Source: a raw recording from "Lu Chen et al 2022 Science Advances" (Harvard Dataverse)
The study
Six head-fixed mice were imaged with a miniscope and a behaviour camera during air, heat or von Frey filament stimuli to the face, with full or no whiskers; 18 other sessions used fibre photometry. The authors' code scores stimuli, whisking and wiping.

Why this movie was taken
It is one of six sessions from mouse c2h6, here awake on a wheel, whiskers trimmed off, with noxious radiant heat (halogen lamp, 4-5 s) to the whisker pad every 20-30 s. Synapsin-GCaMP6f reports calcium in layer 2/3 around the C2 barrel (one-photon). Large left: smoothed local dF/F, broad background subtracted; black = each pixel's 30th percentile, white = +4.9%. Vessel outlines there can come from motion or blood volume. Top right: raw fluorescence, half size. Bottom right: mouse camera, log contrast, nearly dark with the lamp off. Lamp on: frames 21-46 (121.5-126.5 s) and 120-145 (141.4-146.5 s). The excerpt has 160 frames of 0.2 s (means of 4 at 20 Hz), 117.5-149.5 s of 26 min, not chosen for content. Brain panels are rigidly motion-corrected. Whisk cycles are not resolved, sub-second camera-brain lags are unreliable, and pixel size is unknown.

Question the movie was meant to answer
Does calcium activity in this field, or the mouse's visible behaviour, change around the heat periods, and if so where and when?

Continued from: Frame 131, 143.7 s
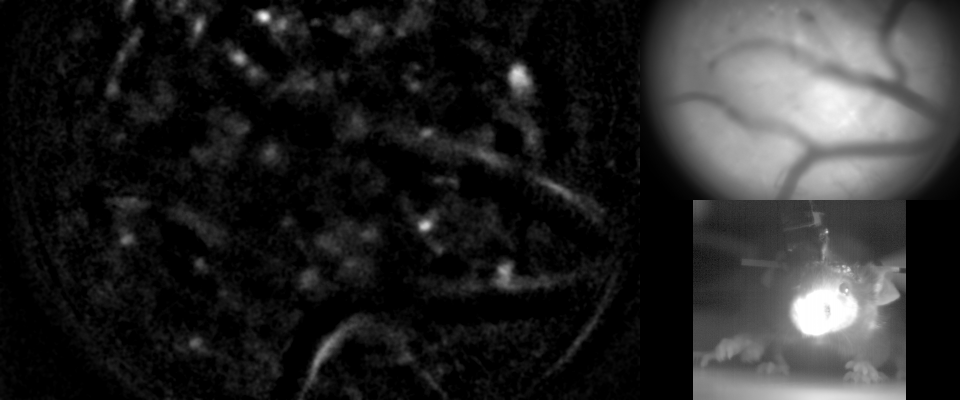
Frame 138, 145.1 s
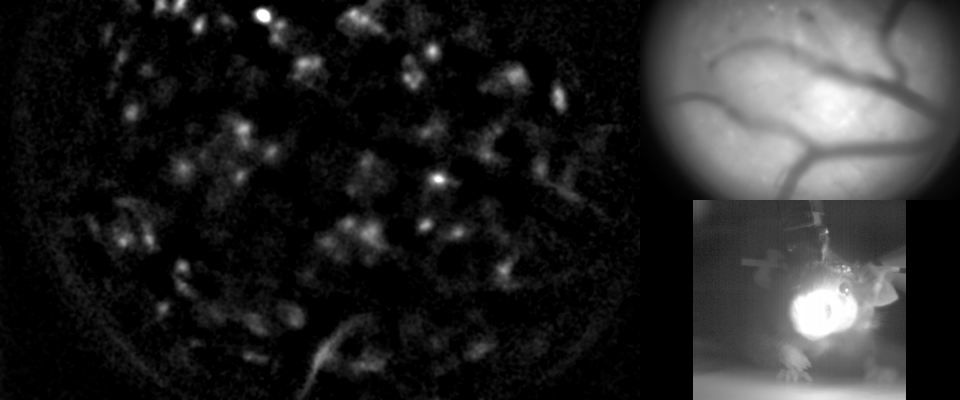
Layer 2/3 now recruits many cells or small groups across the field, 2.5-3.7 s into the second heat. Bright sources rise from about 9 at 143.7 s to 26 at 145.1 s. The build-up is staggered. A pair above the upper vessel and cells below that vessel near its tip strengthen by 144.1 s. A neuron or small group between the large vessels appears by 144.5 s and climbs to 145.1 s, suggesting accumulating spikes. Others emerge beyond the short branch and around the lower vessel, while the source beside that branch dims.

The edges along both large vessels fade by 145.1 s, yet these spots remain, so sideways displacement cannot explain them, though a focus shift might contribute. The first heat also roughly doubled the number of bright sources at this lag, from a higher starting level, but mostly at different sites. A repeated population rise is what nociceptor input could produce, yet the mouse runs throughout both times. In another study, few barrel-field layer 2/3 neurons responded to noxious heat on the whisker pad, unlike those in the surrounding dysgranular zone (PMC9243138). Running or arousal therefore remains plausible.

The forepaws keep stepping, without a wipe. The far-side ear reappears faintly, supporting reorientation rather than a lasting fold.

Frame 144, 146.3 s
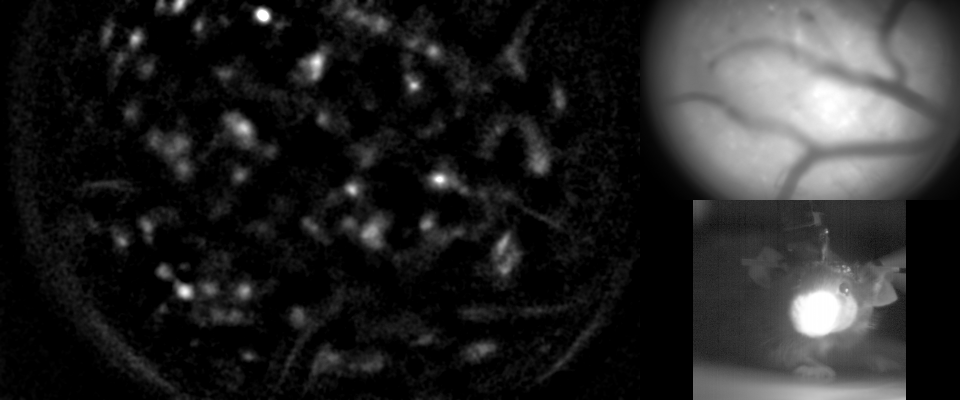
Layer 2/3 sustains its broad activity to the end of the second heat, but cells exchange places rather than building toward a synchronized peak. Between the large vessels, a neuron or small group becomes clear by 145.5 s and strengthens to about 145.9 s, while the brightest source nearby stays active, suggesting continued firing. A source above the upper vessel gains steadily, and another below the lower vessel strengthens from 145.9 s. The source beside the short branch instead fades after 145.3 s. Accumulated heat could be driving part of this activity, but the mouse is still running, so nociceptor input cannot be separated from movement or arousal.

The crescent on the descending branch clears by 145.5 s, then edges return there and elsewhere, with brighter field rims, by 146.1 s. Repeated brain displacement during stepping is likely, and makes the elongated gains near vessels unreliable as firing.

The forepaws change position between frames, without a wipe. The eye remains open as the lamplight begins to change at 146.3 s.

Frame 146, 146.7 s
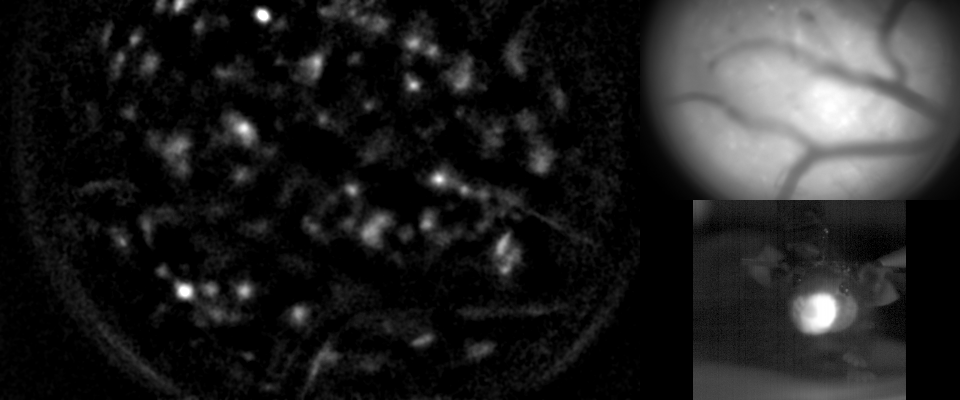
Layer 2/3 carries its broad activity into the dimming of the lamp, with no synchronized rebound or shutdown, as at the first offset. Above the upper vessel, toward the short branch, a neuron or small group absent at 146.3 s emerges by 146.5 s and strengthens by 146.7 s, while a neighbour brightens, suggesting fresh firing there. The strong sources below the lower vessel and between the large vessels largely hold, and a few weaker ones fade. Because GCaMP6f decays over hundreds of milliseconds and the skin probably remains hot, 0.4 s is too short to show whether heat was sustaining these cells.

The mouse is still stepping: the forepaw below the snout stays near there to 146.5 s, then a paw appears farther toward the visible-eye side by 146.7 s, without a wipe. Running therefore bridges the offset and could drive the continuing exchange. The edges on the descending branch become more one-sided and a thin edge sharpens along the upper vessel, again fitting brain displacement rather than firing.

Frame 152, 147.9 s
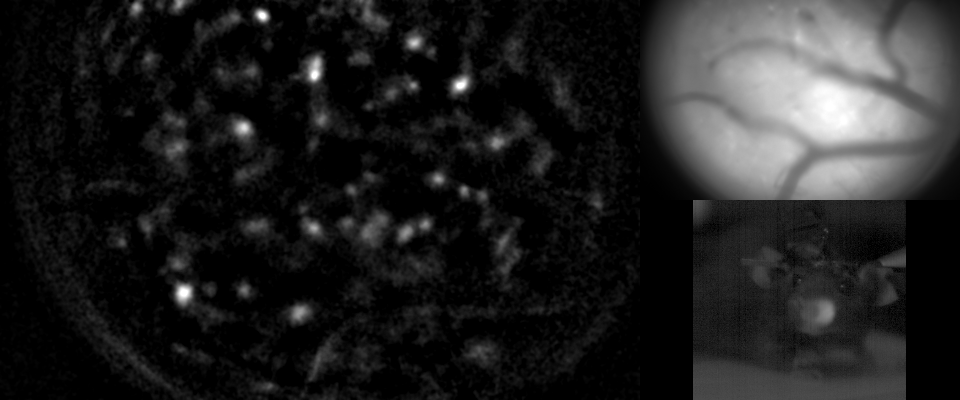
Layer 2/3 begins to narrow its broad active set within about 1.4 s of the second lamp-off, but unevenly, with fresh activity alongside the decline. Bright sources fall from about 24 at 146.9 s to 17 at 147.9 s. Above the upper vessel, toward the short branch, a neuron or small group becomes compact and bright by 147.1 s and stays so; another farther along that vessel strengthens by 147.9 s. One beside the short branch's junction is clear by 147.7 s. The strongest source below the lower vessel holds, which implies continued firing, while its neighbours and several sources between the vessels dim over about a second. The first lamp-off was also followed by a decline within about a second, so fading heat or light could release some cells.

The mouse keeps moving through this decline: pale forms, paws and trunk or a limb, shift below and beside the snout, with no visible wipe. Ongoing movement therefore does not hold all of the recruited cells active, although a drop in vigour cannot be excluded.

Diffuse bands along both large vessels strengthen to 147.5 s, then mostly clear by 147.9 s. Such quick reversal suggests brain displacement or a focus shift, though blood volume could contribute.

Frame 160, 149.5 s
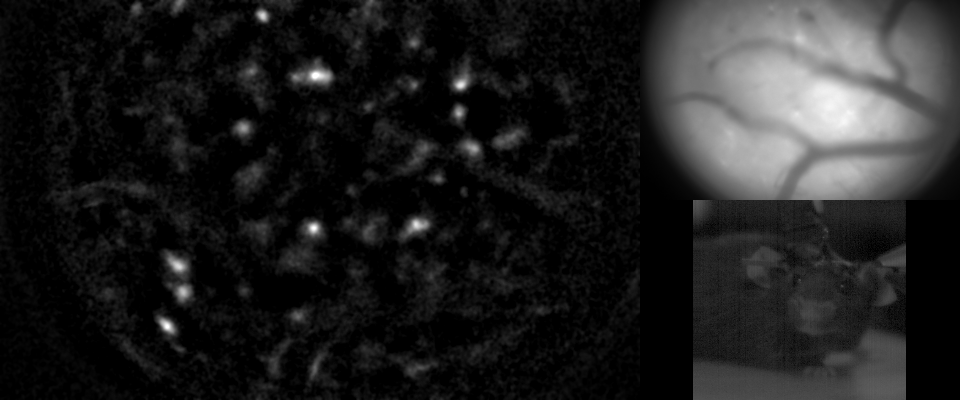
The mouse comes to a halt, and layer 2/3 settles into a smaller but intense active set 2-3 s after the lamp went off. The trunk and ear shift a last time by 148.1 s; from about 148.3 s one forepaw is planted with its digits visible and the body holds its pose, without a wipe. The brightening of a pale form in front at 149.3-149.5 s is a change in room light rather than a step.

Bright sources fall from about 16 to 11, as new cells replace fading ones. Below the lower vessel, a neuron or small group jumps from faint to bright between 148.1 and 148.5 s beside the source already active, and a third brightens by 149.3 s, suggesting staggered bursts. One between the large vessels strengthens by 148.5 s and holds, implying continued firing; new sources also appear around the short branch's junction, while many weaker ones fade. Intense firing of a few cells therefore continues without visible movement or light.

The lower vessel's dark band clears within 0.4 s, again favouring brain movement or a focus shift.

The return toward stillness and toward fewer active cells coincide, as after the first heat, so fading heat and falling arousal remain inseparable as causes.

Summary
Layer 2/3 of this barrel field fires sparsely, because strong inhibition normally lets few neurons respond together. Whisker trimming should reduce contact input, while noxious heat can reach the cortex through trigeminal nociceptors, and movement and arousal also modulate these cells. GCaMP6f reports scattered single cells or small groups that swap places throughout.

The mouse alternates between stillness and stepping. It steps in the dark at about 118.3-121.1, 127.2-128.8, 133.0-138.0 and 139.6-141.2 s, and stands still at about 129.0-132.8, 138.2-139.2 and 148.3-149.5 s. In both trials the lit forepaw stays planted briefly, then the mouse runs from 122.3 and 142.7 s.

Both heats bring broad, staggered recruitment: bright sources rise from about 12 to 21-26 (123.7-126.4 s) and from about 7 to 23-29 (144.7-146.9 s). Both rises shrink within about a second of lamp-off, without a synchronized rebound or shutdown. A smaller rise, to about 17, accompanies stepping in the dark (135.8 s), and activity is lowest around stillness (131.4-134.0 s).

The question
Yes, both change around the heat periods, but the movie does not show that heat is the cause. Running begins about 0.8 and 1.3 s after the lamp, without a visible wipe. Comparable stepping bouts also start in the dark, so lamp onset is not required for running.

Calcium activity rises in both heats, from about 1.5 s after the first onset and 2.5 s after the second, about 0.8-1.2 s after running starts. Recruited sources lie on both sides of the upper vessel, between the large vessels and around the lower one. The size of the rise repeats, but the sites mostly do not: only about as many strong sources are shared as chance predicts. The rise exceeds that in any dark stepping bout here, which leaves room for heat, light or more vigorous running.

Comparison recordings favour movement or arousal as a large part of it. In the same mouse with whiskers, and in another trimmed mouse, a heat met by movement brought recruitment and one met by stillness brought almost none; in a third mouse, however, cells were recruited while the limbs stayed still. In other studies running alone raises layer 2/3 activity (PMC6565743), and few barrel-field layer 2/3 neurons respond to noxious heat on the whisker pad (PMC9243138). No heat-specific site or latency is established.

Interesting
1. One source far above the upper vessel switches on about 1.8-1.9 s after both lamp onsets (123.3 and 143.3 s), saturates, and stays silent during the dark stepping at 135-138 s, though it flickers weakly near 120.7-122.5 s. It could prefer heat, light or fast running. Confidence is high for the timing, low for the cause. Follow it across all heats in the session and compare with matched running, ideally under two-photon imaging.

2. Stepping stops around each lamp onset, and the forepaw pauses before running. A brief freeze, then escape as the skin warms, is possible. Confidence is moderate for the sequence, low for its cause. Use infrared video, a wheel encoder, skin temperature and light without heat.

3. The lower vessel looks 5-8% wider, with diffuse bright flanks, during the first run (123.1-125.3 s), widens slightly at 135.8 s, and is narrowest near 140.0 s; the second run widens it far less. Dilation, neuropil activity or a focus shift could cause this; sideways displacement is too small to explain the first episode alone. Confidence is low for any one. Measure vessel diameter directly and repeat with calcium-insensitive GFP.

